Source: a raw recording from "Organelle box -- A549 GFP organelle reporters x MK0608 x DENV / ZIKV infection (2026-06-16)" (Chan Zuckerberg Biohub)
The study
Live human lung adenocarcinoma cells (A549), each well carrying one GFP organelle marker and one mCherry virus reporter, are filmed with or without dengue or Zika virus, and with MK-0608 (an inhibitor of viral genome replication) or its solvent DMSO.

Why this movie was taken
It is one of 16 fields of dengue virus plus 30 uM MK-0608, collected alongside dengue plus DMSO and uninfected wells with either treatment. It was not chosen for what it shows. Top left: GFP-TOMM20 (mitochondrial outer membrane), maximum projection that may not span the whole cell depth. Top right: label-free phase, one plane. Bottom left: mCherry pAL40, a dengue infection sensor; from general knowledge, such sensors are anchored in the endoplasmic reticulum and move to the nucleus when cut by the viral protease. Bottom right: merge, GFP green, mCherry magenta. Four frames, at 0, 6, 12 and 18 h after the first; filming began a few hours after virus was added, dose not given. 0.353 µm per pixel; gamma 0.7, fixed contrast, bright parts can saturate; no bleaching, drift or focus correction. Cells can move, divide or detach unseen between frames.

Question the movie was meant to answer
With dengue virus and MK-0608 present, do the sensor's location, the mitochondria or the cells' shape and number change over 18 h, and in which cells?

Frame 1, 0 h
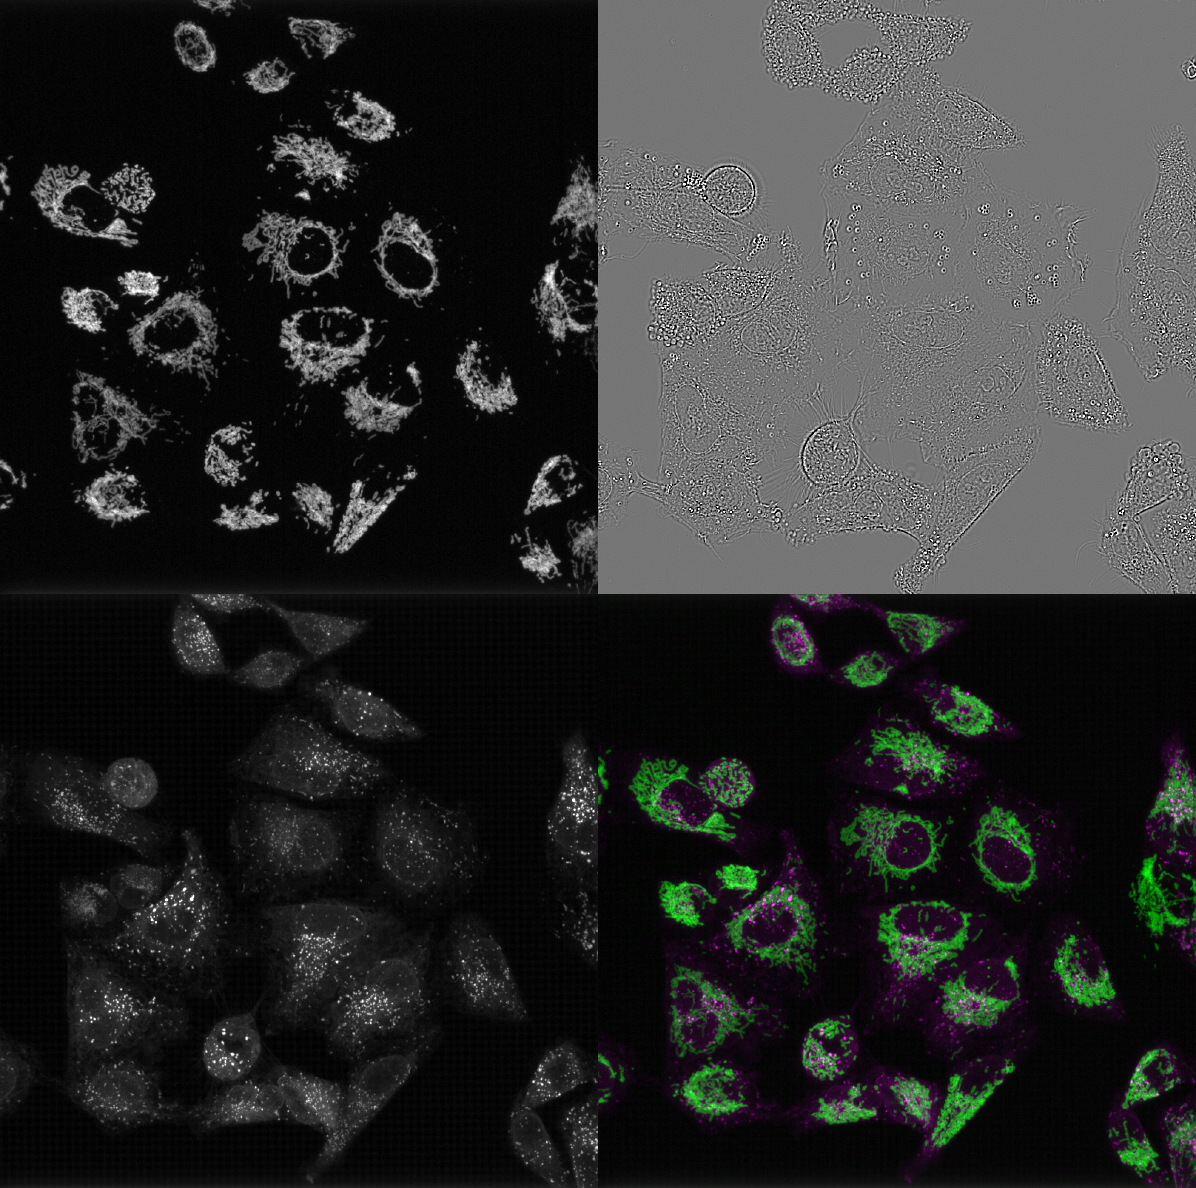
These A549 cells carry two reporters: TOMM20 marks the mitochondrial outer membrane, and pAL40 responds to dengue infection. Dengue translates its genome at the endoplasmic reticulum (ER), and its NS2B-NS3 protease should cut the ER-anchored sensor, freeing mCherry to enter the nucleus. MK-0608, a nucleoside analogue, is known to stop the viral polymerase extending RNA. Incoming genomes could still be translated, but without amplification protease should stay scarce, so the test is whether nuclei stay dim while mitochondria and cells remain healthy.

At this point no cell shows clear nuclear accumulation of the sensor. Most hold a dim cytoplasmic haze plus bright puncta, many beside the nucleus; these are probably lysosomes or other vesicles holding degradation-resistant mCherry, not evidence of infection. Early or low-level infection would look the same.

Most cells are spread and keep tubular mitochondria in networks around the nucleus, with no general fragmentation. Two cells have rounded up. The upper one, with short mitochondria scattered throughout and sensor haze filling the cell, is probably in mitosis; the lower one retains thin fibres to the substrate and could be dividing or detaching. A few small, granular cells at the left of the group have compact mitochondria, perhaps from recent division or stress.

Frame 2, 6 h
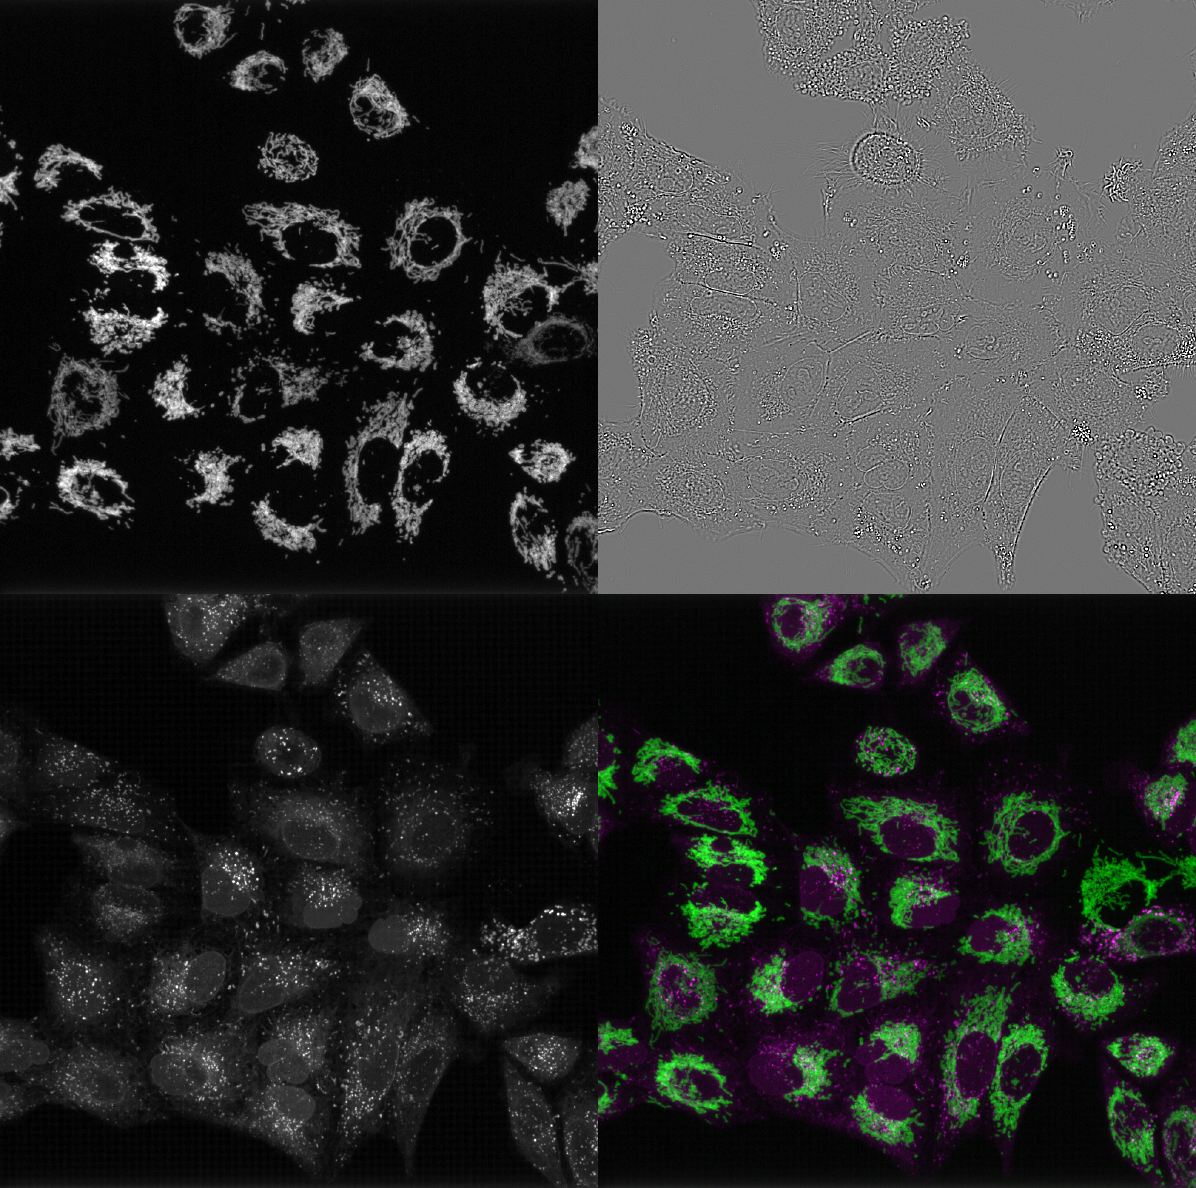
A subset of cells now has more sensor in the nucleus, as expected if viral protease has begun cutting pAL40. The step is modest: in the centre and lower part of the group, about a third of the nuclei that can be read are at least twice as bright as their surrounding cytoplasm, while several neighbours above keep dim nuclei. Few nuclei in the uninfected wells look like this at 6 h, with or without MK-0608, so simple leakage is unlikely. Protease made from incoming genomes, or replication that escaped MK-0608, could do it. The puncta persist in uninfected cells too and are not the signal to read.

Some of the sensor-positive nuclei are already notched or lobed beside a cap of puncta and mitochondria. In many of these cells the mitochondria crowd to one side of the nucleus, whereas several dim-nucleus cells keep tubular rings. One-sided mitochondria were present at 0 h, so infection need not be the cause, and there is no general fragmentation.

Both earlier rounded cells have left their rounded state and the group is more crowded, so they probably divided. The mirror-image pair at left is not their product: with its dense, compact mitochondria it is probably the two small granular cells of 0 h, now spread. A newly rounded cell with retraction fibres is probably entering mitosis. At the right edge a cell with coarse puncta, faint TOMM20 and a sensor-dim nucleus looks unwell, but there is no wave of death.

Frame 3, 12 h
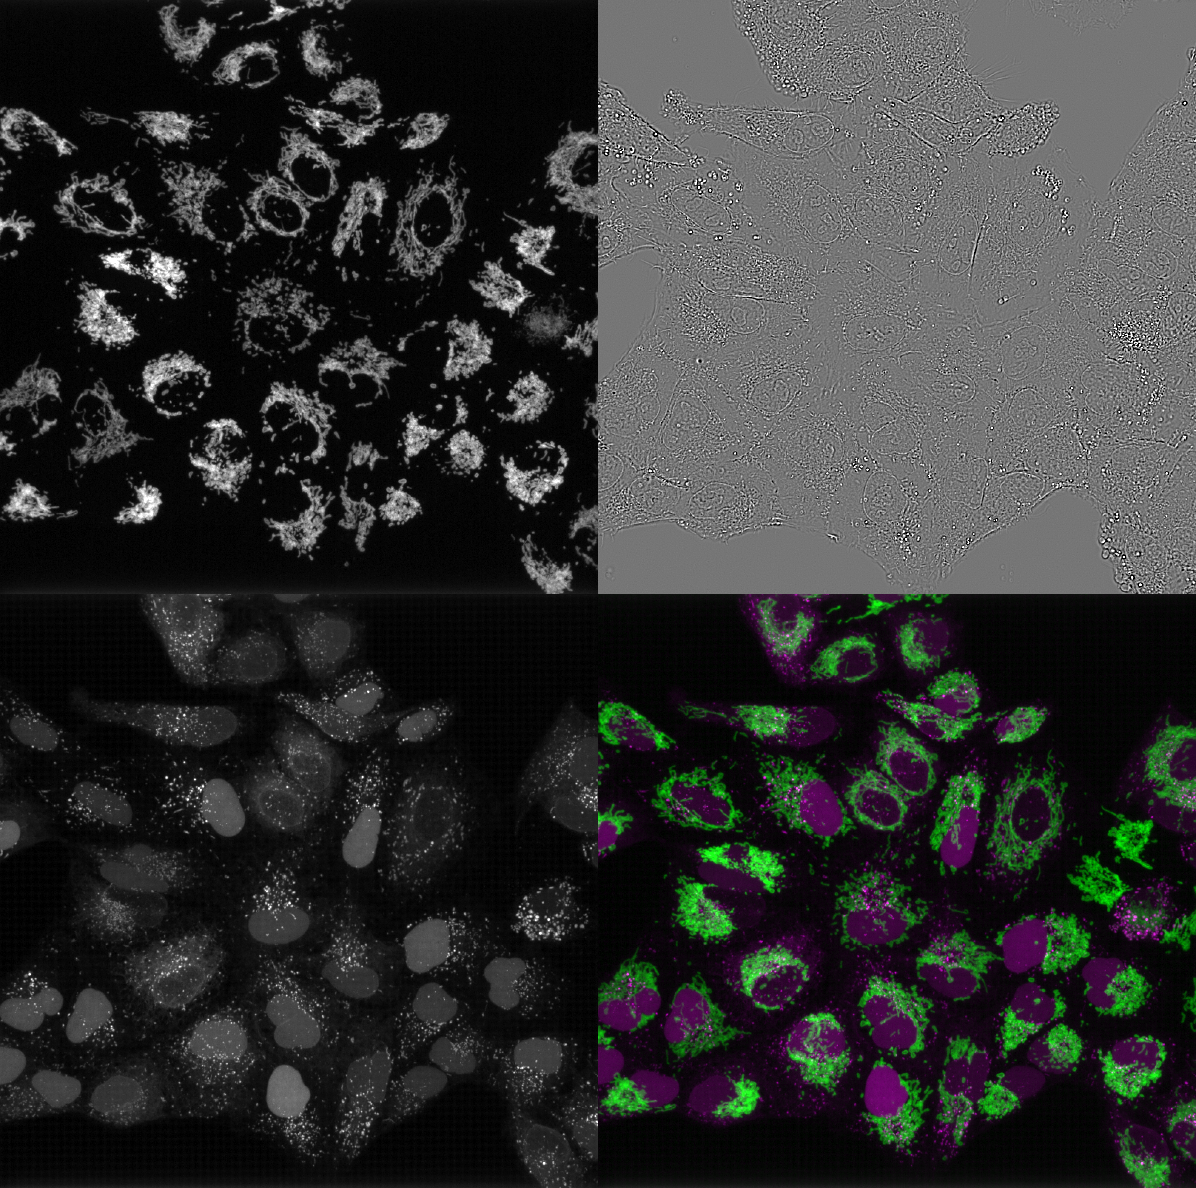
Most cells now hold cleaved sensor in the nucleus. Many lower and central nuclei are brighter than at 6 h, and nuclei in the upper group have joined them. Uninfected cells, with or without MK-0608, show no such rise at 12 h, so this depends on the virus and is most simply read as protease cutting. MK-0608 is therefore not keeping protease activity negligible. It may still be slowing it: fewer nuclei are strongly bright here than in the dengue plus DMSO fields at this time, although that compares only a few fields from one well of each. mCherry is stable, so even scarce protease could build this signal up.

Brightness differs widely between cells, as uneven infection or sensor expression would produce. A close pair and a large neighbour keep dim nuclei and long tubular mitochondrial rings. The pair still carries a strong cytoplasmic haze with a bright nuclear rim, as uncut ER-anchored sensor should, so it expresses the sensor but has little protease. A cell at left also has a dim nucleus, yet its mitochondria are massed on one side. Many bright-nucleus cells have the same one-sided mass, but it is common in uninfected cells as well, so it does not mark infection. Several bright nuclei are indented; an infected ER crowding the perinuclear space is one possible cause, crowding between cells another.

The mitotic-looking cell is no longer rounded. The group is denser and mostly attached. The granular cell at right, whose TOMM20 was already faint at 6 h, is now blurred and compact with coarse puncta and may be dying or lifting off; its nucleus never gained sensor.

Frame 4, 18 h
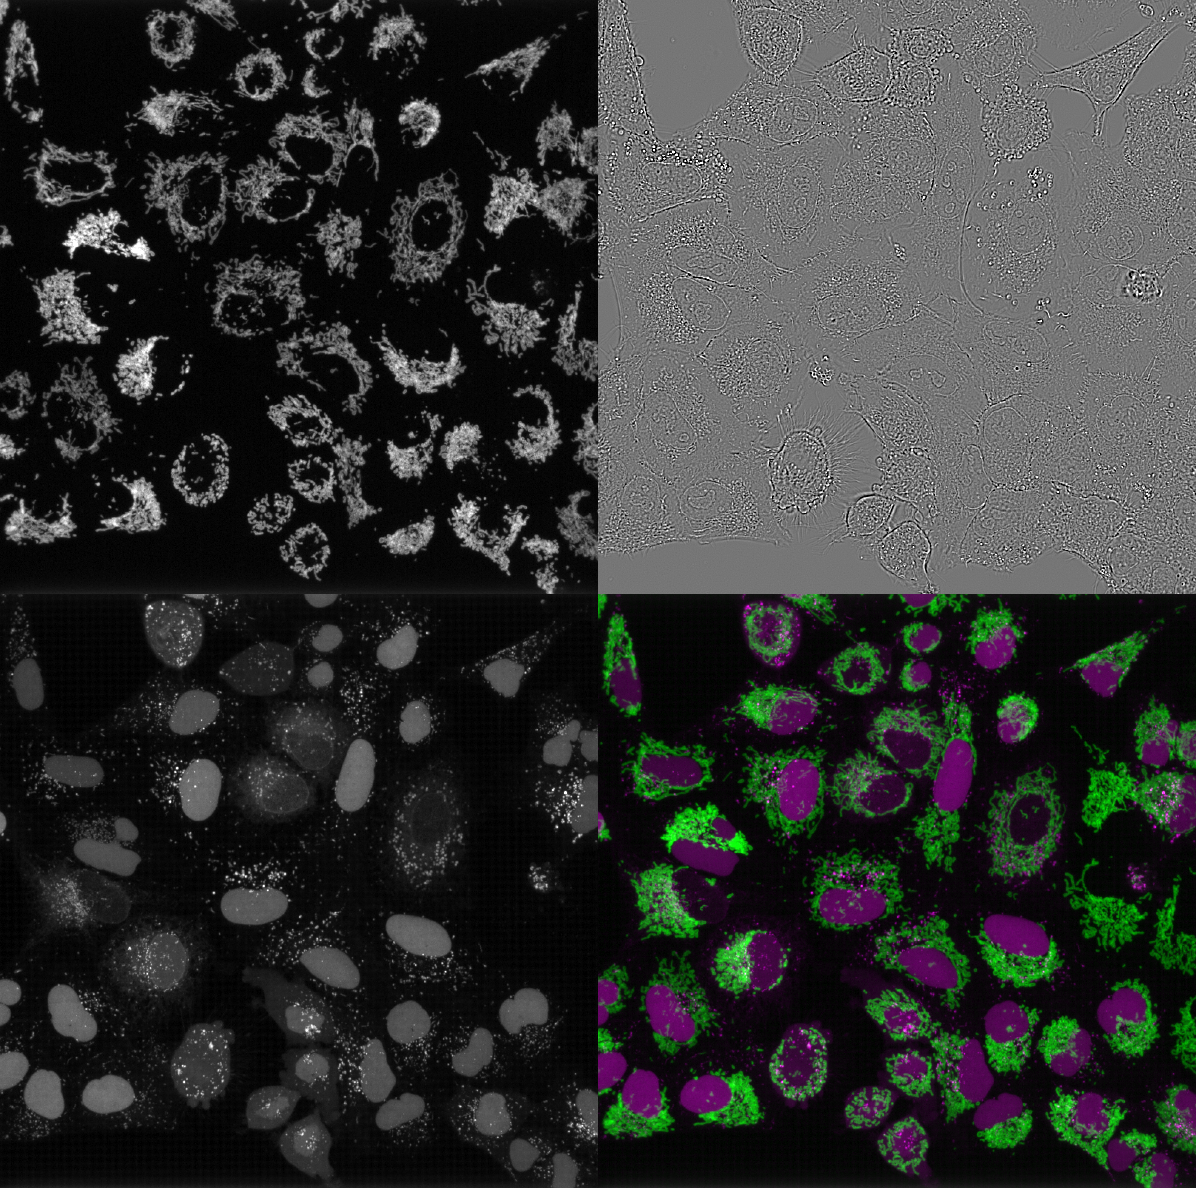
Cleaved sensor keeps building up: roughly five in six nuclei now clearly outshine their cytoplasm, and the typical nucleus is about twice as bright as at 12 h. Haze has drained from these cells' cytoplasm, as it should if the uncut ER pool is being used up. Uninfected cells show none of this after the same 18 h, with either treatment, so it is virus-dependent. The dengue plus DMSO fields reached a comparable state by about 12 h, so in these fields MK-0608 seems to delay the readout rather than prevent it. The large ring-bearing cell, the close pair and a cell at left remain dim; the pair keeps a reticular haze with a nuclear rim, so its sensor is present and mostly uncut, consistent with little or no infection.

Sensor-positive cells still divide. A low central cell whose nucleus was bright has rounded up on retraction fibres, with short, scattered mitochondria and mCherry throughout, as expected once the nuclear envelope breaks down. Beside it, two bright-nucleus cells have apparently given way to four small ones with sensor in both cytoplasm and nucleus, probably daughters still re-importing it; their haze need not be uncut sensor. In the upper group, two very small adjoining cells with bright nuclei may be another recent pair.

Mitochondria still do not follow the sensor: some bright nuclei sit within tubular networks, while the dim-nucleus cell at left keeps a one-sided mass. The granular cell at right has shrunk to a remnant with almost no TOMM20, so it probably died, without wider loss.

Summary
In these A549 cells, the ER-anchored pAL40 sensor should release mCherry to the nucleus when dengue protease cuts it, while MK-0608 should limit protease by blocking genome amplification. At 0 h no nucleus clearly accumulated sensor; cells held reticular haze and puncta that are probably lysosomal and also occur in uninfected cells. By 6 h a subset of central and lower nuclei were modestly sensor-positive. By 12 h most were, including upper cells, and by 18 h roughly five in six nuclei clearly outshone their cytoplasm, with typical nuclear brightness doubling from 12 to 18 h. Uninfected wells with DMSO or MK-0608 showed no such rise, so the change is virus-dependent. A similar dengue sensor stays out of the nucleus in mock cells, starts to shift about 8 h after infection and reaches half its signal at about 14 h (PMC9640912). Meanwhile the cells kept cycling: rounded cells at 0 and 6 h were no longer rounded in the next frame, and at 18 h one bright-nucleus cell looked mitotic beside probable new daughters. Mitochondria stayed tubular or clustered, without general fragmentation outside mitotic-looking cells.

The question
Largely answered for this field. The sensor's location clearly changes: nuclei go from dim (0 h) to positive in a subset (6 h), most (12 h) and most strongly at 18 h, sparing a large ring-bearing cell, a close pair and a cell at left. Mitochondria often mass on one side of the nucleus, but this also occurs at 0 h, in a dim-nucleus cell and in uninfected wells, so no link to sensor state is established. Cell number rises from roughly 28 to 45, by division and perhaps arrivals; most cells stay spread, and one granular cell, abnormal from 6 h and never sensor-positive in the nucleus, probably died. Uninfected wells rule out a virus-independent cause as far as they were sampled. Dengue plus DMSO fields had about 24 strongly bright nuclei each at 12 h, against 12 here and 3 in a second field of this well, but the gap was small by 18 h. MK-0608 thus appears to delay cutting, not stop it; with one well of each and differing cell density, the size of the effect is uncertain.

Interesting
First, many bright-nucleus cells have little cytoplasmic haze left at 18 h, so most soluble or uncut sensor may have been converted, making nuclear brightness a poor measure of protease level and letting a partly inhibited infection catch up on this readout. Reported half-effective doses of this drug against several flaviviruses are 5 to 15 µM (PMC4862633), so 30 µM may leave residual replication; translation of incoming genomes is the alternative. Moderately sure of the pattern, unsure of the cause; blot cut and uncut sensor, and measure viral RNA and NS3 in the same wells.

Second, the dim close pair at 12 and 18 h lies near the cell that was rounded at 6 h, but also near a tubular, dim cell that could equally be one of them or their mother. They still hold uncut-looking sensor, so they may be sisters sharing an uninfected state; conversely, daughters of bright cells could inherit cut sensor without new cleavage. Lineage is a guess; film every 10 minutes, then stain for NS3 or double-stranded RNA.

Third, several sensor-filled nuclei are indented or lobed from 6 h, often against the mitochondrial mass, and a few small sensor-filled bodies lie beside nuclei at 18 h. Lobed nuclei are conspicuous in dengue plus DMSO fields, so the drug is not needed, but some occur in uninfected cells too. ER crowding is plausible, since Zika virus concentrates ER beside the nucleus (PMC10754076); micronuclei after faulty division are another possibility. The shapes are fairly clear, the identity uncertain; stain DNA and lamin in three dimensions in all four conditions.

